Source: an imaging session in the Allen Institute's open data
# The motor cortex stirred during a task, but the rewarded neuron kept its habits

For sixteen minutes, a mouse could earn water by activating one neuron in its motor cortex. Mice usually improve at this within minutes. This one did not. It won 9 of the first 34 trials and 9 of the last 34, about what the neuron's resting activity would have earned with no task at all.

The surrounding cortex was far from idle. A group of twelve other cells broke into shared bursts several times as often during the task as at rest. Two cells fell quiet after those bursts, and one switched on when the mouse drank. The session shows a circuit that grows busier while the one cell that matters carries on much as before.

## The circuit and the task

Layer 2/3 of primary motor cortex combines input from sensory cortex, thalamus and its own recurrent connections, and passes the result to the deeper cells that command movement. A brain-computer interface gives one of its cells, the conditioned neuron, a direct effect on the world. The brain must then discover which of its many fluctuations caused the reward. In the published version of this task, success rose by about 23 percentage points within 40 trials, and the conditioned neuron roughly doubled its response while most other cells changed little (Daie and colleagues, 2026, bioRxiv preprint).

The mouse here was a head-fixed, one-year-old female whose excitatory neurons made the calcium indicator GCaMP6s. Twenty-one cells, chosen by the experimenter, were followed 125 µm below the brain surface at 19 frames per second. Activity is given as the percentage rise in fluorescence above each cell's baseline. It reflects spiking, blurred over about a second.

Each trial began with a sound cue as a water spout pulled back out of reach. Whenever the conditioned neuron's brightness exceeded a threshold, the spout stepped closer, and faster the brighter the cell. Eleven steps, or 6 mm, within ten seconds let the mouse lick for water. The next trial waited until the neuron had been quiet for half a second. A resting recording of 3.4 minutes came before the task.

This session had one unusual feature. Every trial, won or lost, ended with a period logged as light stimulation, during which the microscope was blind for typically 2.5 seconds. The records do not say what the light was meant to act on, or what two brain injections made months earlier contained.

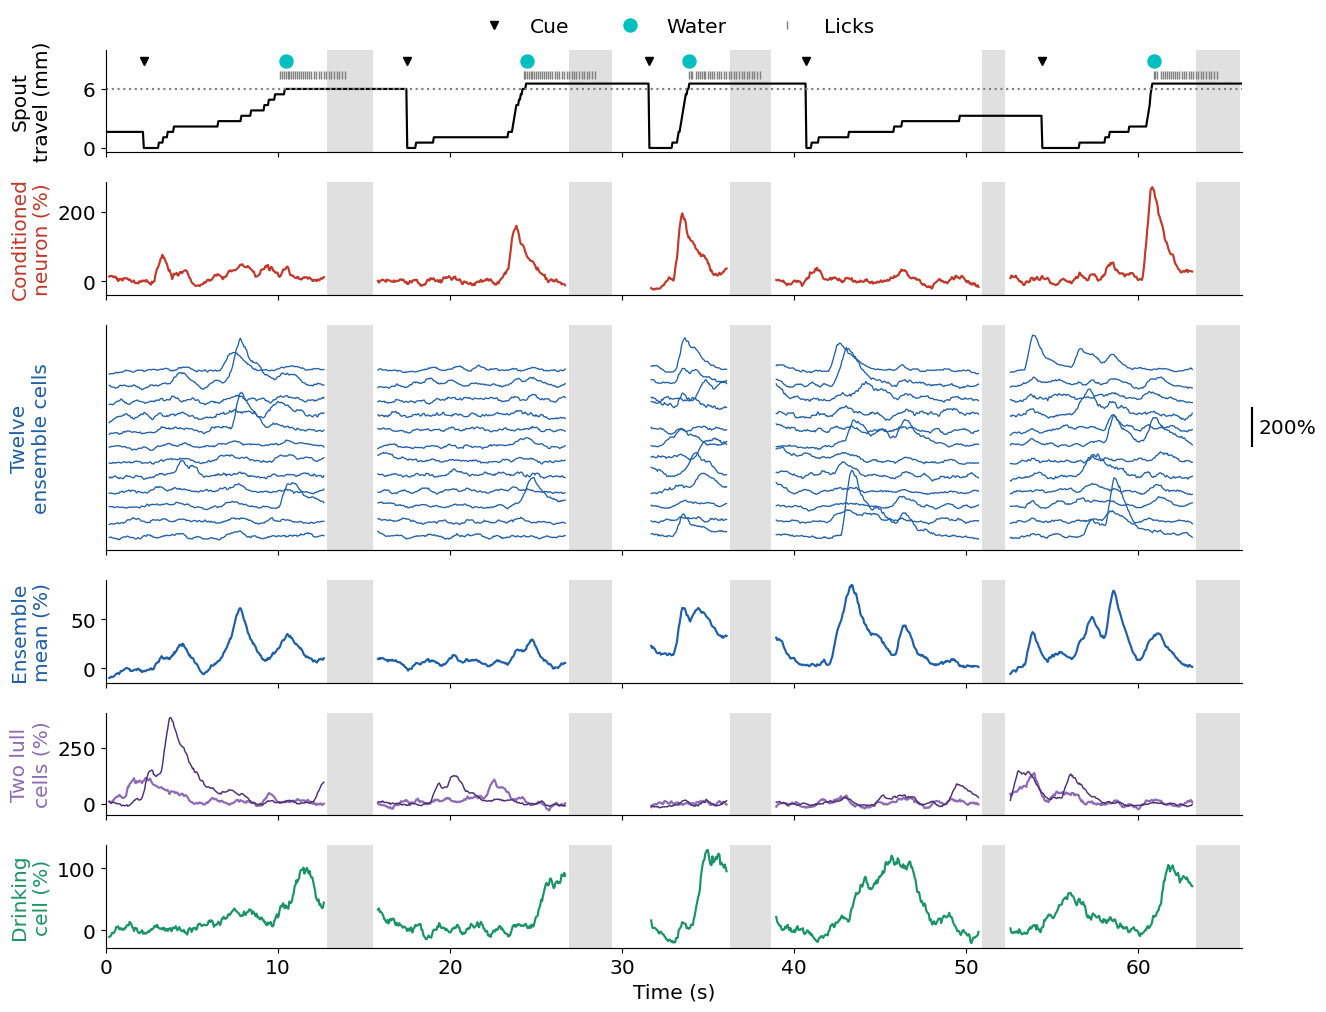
These five consecutive trials come from the session's best run; grey bands mark the blind periods, and the white gap a moment when the image was out of register. In the second trial, a large event in the conditioned neuron pulls the spout in while the twelve-cell group, here called the ensemble, does little. In the third they rise together, and in the fifth the ensemble bursts two seconds before the neuron. In the fourth, the ensemble bursts strongly, the conditioned neuron stays almost silent, and the trial is lost.

## The conditioned neuron kept its resting habits

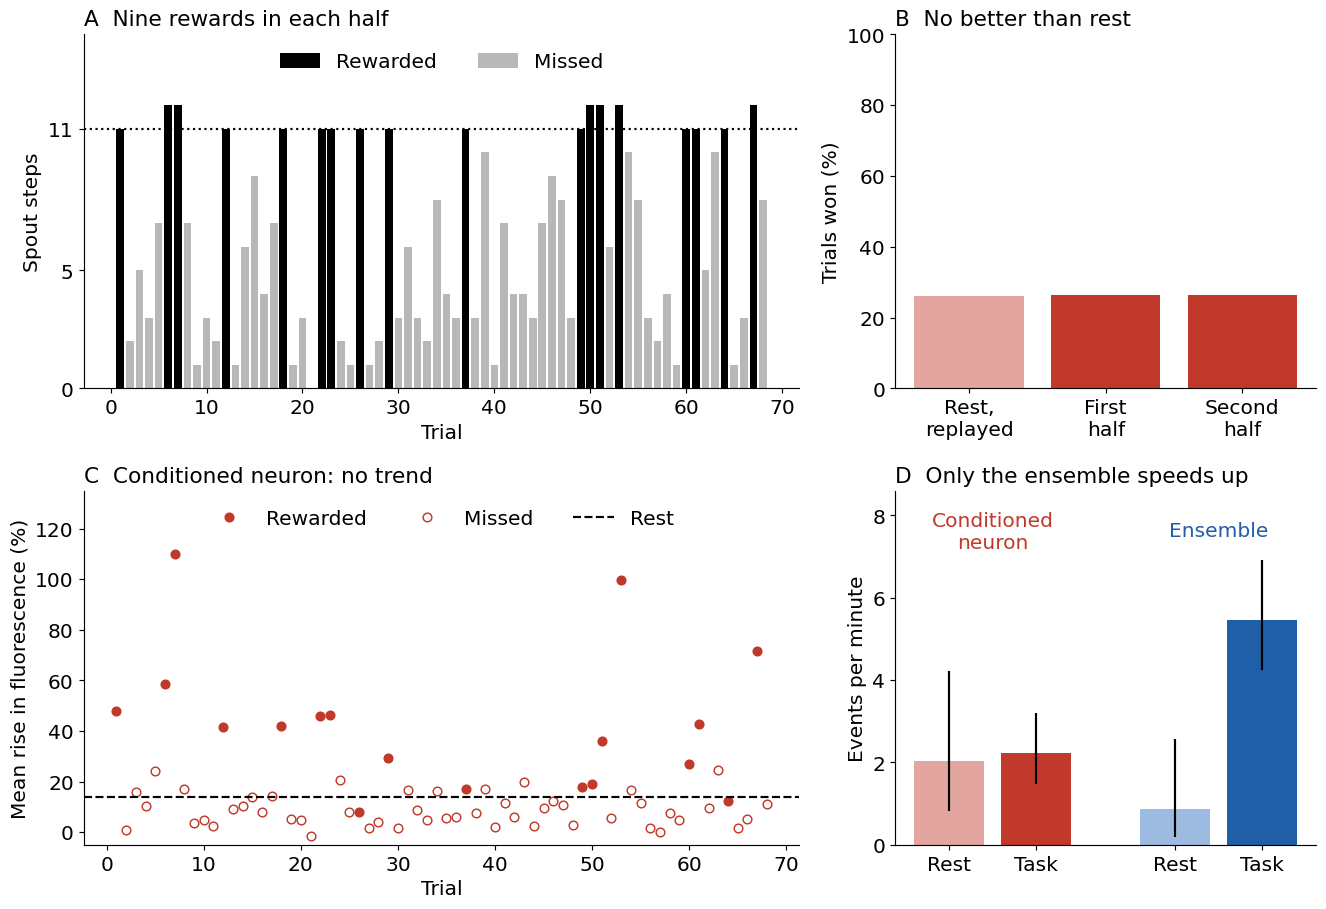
Success depended on rare, large events. The conditioned neuron more than doubled its brightness in 15 of the 18 rewarded trials and in only 3 of the 50 misses. These events came 2.0 times a minute at rest and 2.2 times a minute during the task, although the seven resting events are too few to exclude a sizeable difference. The neuron's average activity per trial was 19% in the first half and 16% in the second. The uncertainty on that change runs from a 13-point fall to a 7-point rise, so a doubling with practice is very unlikely. None of the other twenty cells showed a significant trend across trials either.

When the neuron's resting activity, scaled to its brightness during the task, is played through a model of the spout that closely reproduces the real steps, it wins about 26% of trials. The mouse also won 26%. The exact agreement is a coincidence, since so short a rest allows anything from 13 to 39%, but nothing beyond spontaneous firing is needed to explain the score. One reward did not promote the next: success was 28% after a win and 24% after a miss.

The mouse still wanted the water. It collected all 18 rewards, typically a tenth of a second after the spout arrived, and licked at about seven times a second. Nor did the task get harder. The cell dimmed by about 8% over the session, but the threshold was lowered by 15%.

The simplest account is that the neuron went on receiving its usual occasional strong input, and the spout turned some of those moments into water.

## The spout often moved when the neuron was nearly silent

The spout moved on 49 of the 50 missed trials, by a median of three steps. Of all 420 steps made during trials, 40% came when the neuron's activity in the surrounding half second was less than 30% above baseline. On missed trials that share was 61%, and on rewarded trials 19%.

The reason is that the threshold lay only two to three times the frame-to-frame noise above baseline. One bright frame could trigger a step, whether it came from photon noise, a small calcium event or the glow of nearby axons and dendrites. As the threshold came down, steps during quiet periods rose from 2.8 per ten seconds in the first half to 3.9 in the second.

A brain can only find the right cell if the feedback depends on that cell. Here a quick run of steps was informative, but a single step often was not. This need not have prevented learning, however. In the published task the threshold was lower still, at the cell's median resting brightness, and the mice learned.

## Twelve other cells burst more often during the task

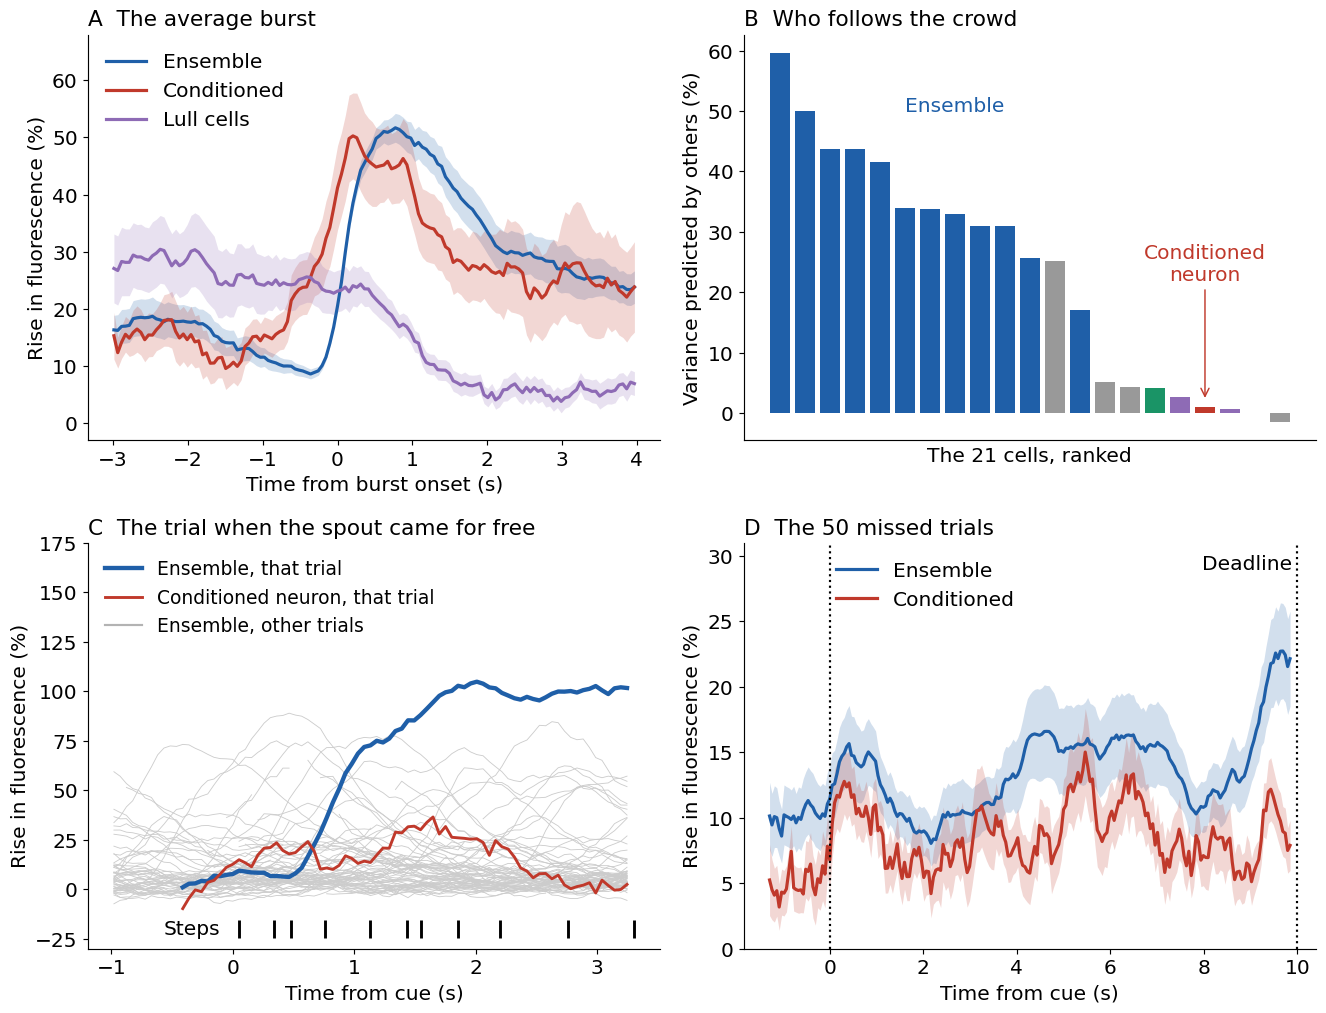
Twelve of the 21 cells tended to rise and fall together. They produced 69 bursts during the task, each typically lasting two seconds and lifting their average brightness by 60%. Membership varied, with a median of five cells responding strongly in any one burst. The cells kept no fixed firing order.

Bursts came 5.5 times a minute during the task and 0.9 times a minute at rest (p < 0.001). Rest contributed only three, and the increase ranges from threefold to ninefold depending on how large a burst must be to count. The rate did not adapt, at 5.4 a minute in the first half and 5.5 in the second, and bursts continued between trials. In a short block before the task, which had the same kind of blind periods, the rate was intermediate at 3.0 a minute. The increase may therefore reflect the light or general arousal as much as the task itself.

The bursts probably accompany body movements. The brain was displaced by a median of 0.9 µm during bursts, against 0.4 µm in quiet moments, as expected if the animal tensed or shifted. Movement-related activity is known to be widespread in the mouse brain (Wang and colleagues, 2025, Nature Neuroscience). No video was available to confirm it here. There is also reason for caution: in rat motor cortex, the cells most tied to the population were the least tied to body movement (Kells and colleagues, 2019, Nature Communications).

The bursts are unlikely to be only an optical effect. The displacements were much smaller than a cell body, and ensemble cells brightened two to nine times as much as cells that barely took part. Shared background glow does contribute. Removing an estimate of it lowers the average correlation between ensemble cells from 0.39 to 0.27.

## The conditioned neuron joined the bursts but also fired alone

The conditioned neuron rose about as high as the ensemble in the average burst (panel A). It doubled its brightness in 13 of the 69 bursts, or about one in five, and a typical ensemble cell did so about as often. Seventeen of its 28 large events fell within a second of a burst, where chance would give eight. Most bursts still earned nothing: only 9 of the 56 that began during a trial were promptly followed by water.

What set the neuron apart was its activity at other times. About four in ten of its large events came away from bursts, against one in ten for a typical ensemble cell. On held-out trials, the other twenty cells predicted a median 34% of the fluctuations of an ensemble cell, as expected of cells grouped for their similarity. They predicted only 1 to 3% of the conditioned neuron's (panel B, where purple and green mark cells described below). That share rose to about 10% within trials once delays were allowed for.

The conditioned neuron also tended to come first. The ensemble followed it by 0.1 to 0.15 seconds at rest and between trials, but by about 0.7 seconds while the neuron controlled the spout. The long delay came mainly from wins, when water was about to arrive; on misses it was about 0.3 seconds. These are rough estimates from few events.

One trial hints at a reason for the longer delay. On trial 26 the threshold was briefly set at about the neuron's baseline, so the spout came in, and the trial was won, without any large event in the cell (panel C). The ensemble began to rise 0.6 seconds after the first step, more than two seconds before the tongue touched the spout. Between one and three seconds after the cue it averaged 93%, the highest of all 68 trials and about ten times the median, though several bursts at other moments were about as large.

There may be two links. A common input could sometimes reach the neuron and the ensemble almost together. A slower route could run outside the head: the neuron moves the spout, the mouse notices, and the ensemble reacts. The second route rests heavily on one trial, and the neuron's few large events between trials, with the spout parked, were also followed by a rise in the ensemble. Nor can it explain all bursts, because 45% had no spout step in the preceding second, and isolated single steps produced no reliable response in any individual cell.

## The cue did little, and the ensemble sometimes rose near the deadline

No cell responded reliably to the cue once the number of cells tested is allowed for. The conditioned neuron rose by a mean of 12 percentage points (p = 0.007 on its own), but the rule that it must be quiet before a trial favours such a rise. It came largely from seven trials, the median was 3 points, and it did not grow with practice. A weak cue response is no bar to learning: in the published task, conditioned neurons were chosen for having one.

More surprising was the end of missed trials (panel D). In the last second before time ran out, the ensemble averaged 21%, against 13% over the preceding eight seconds (p = 0.014, allowing for the window having been picked by eye). Five of the 50 trials supplied about 70% of this rise, and the median trial gained only about 3 points. Nothing in the task's program announces the deadline. The conditioned neuron barely joined in, at 10% against 8%.

The mouse may have learned how long a trial lasts, and sometimes moved in a last effort or in anticipation of the light. This reading is tentative. Across all trials still running, bursts began roughly twice as often in the last two seconds as earlier, but the excess shrank to chance when smaller bursts were counted. The rise did not grow in later trials, where learned timing should have made it stronger. It was also nearly absent when the spout made no late step, so it could be partly a reaction to the spout.

## Two cells were active in the lulls

Two cells behaved opposite to the ensemble. They were active in the gaps between bursts and faded once a burst began. One fell from 19% beforehand to 4% about two seconds after burst onset, and the other from 31% to 7%. Both were reliably lower when the ensemble had been active over the previous two seconds (correlations of −0.31 and −0.23, each beyond all 1,000 time-shifted comparisons).

The drop appeared in both halves of the session and on missed trials, so drinking does not explain it. Background glow would have pushed these cells up during a burst. The two were only weakly correlated with each other (0.15), so they seem to share a stop signal more than a common drive. One of them built up during unrewarded waiting, from 15% early in missed trials to 30% late.

Local inhibitory cells recruited by the burst could silence them. They could also lose an input that is present only during stillness. In layer 5 of mouse motor cortex, some cells fire less during movement because their membrane potential fluctuates less, while others receive extra excitation (Schiemann and colleagues, 2015, Cell Reports). This recording cannot distinguish those mechanisms.

## One cell signalled drinking better than the other twenty together

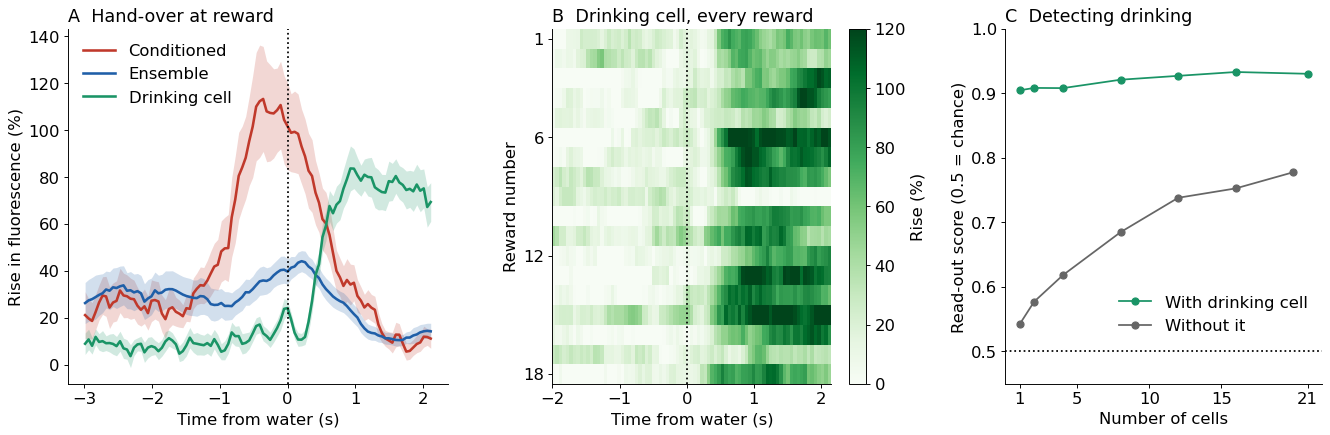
Around the average reward, activity passed from one set of cells to another. The conditioned neuron peaked about 0.4 seconds before the water, as the task requires. The ensemble peaked 0.2 seconds after it, then fell from about 41% to 12% within two seconds, while the mouse was licking hard. Whatever the ensemble represents, it is not rhythmic licking.

A single other cell took over. It began to rise about 0.35 seconds after the water and held an average of 76% during drinking, up from 11% beforehand. It responded to 17 of the 18 rewards and did not habituate, averaging 69% for the first nine and 83% for the last nine. Measured brain motion did not account for the response.

This cell alone identified drinking on held-out trials with a score of 0.90, where 0.5 is chance and 1 is perfect. All 21 cells reached 0.93. Without it, eight cells reached 0.68 and all twenty only 0.78. In this small sample, having the right cell mattered more than having many.

It was probably not simply a tongue-contact cell. Four short bouts of licking at a dry spout produced no sustained rise, although another, eleven seconds after a reward and perhaps on leftover water, drove it above 100%. It was not a pure reward cell either. Of its 40 sizeable events, 25 came outside the first seconds of drinking, including one in the lost trial in the first figure. Reward-related responses are known in mouse motor cortex (Lee and colleagues, 2022, eLife). The delay and the events without water suggest that this cell follows a mouth movement or posture that drinking reliably brings on, such as swallowing. That remains a guess.

## What the failure does and does not show

The light is an obvious suspect for the lack of learning. It followed wins and misses alike. On 14 of the 18 wins it began while the mouse was still drinking, though the licking carried on, typically for almost two more seconds. It also left no obvious mark on these cells. In about the first second after vision returned to the microscope, the ensemble averaged 12%, close to its 15% during trials, and longer blind periods had no greater effect. The conditioned neuron was more active in the short block with blind periods before the task (32%, against 14% at rest), but that block held only four large events. With no light-free trials and no view of the cells during stimulation, an effect on plasticity can be neither shown nor excluded.

This is one session in one mouse, with 21 selected cells and only 18 rewards. It shows that a group of motor cortex cells can burst more often during a task, and another cell can mark nearly every reward, with no detectable growth in the activity that earns the reward. Why remains open. The conditioned neuron was active, it took part in the circuit's commonest pattern, and its large events were usually paid when they fell within a trial. The light may have blocked the strengthening of its inputs, or about one reward a minute may have been too little to learn from in sixteen minutes. Conditioning the same neuron with the light withheld would test the first of these guesses.

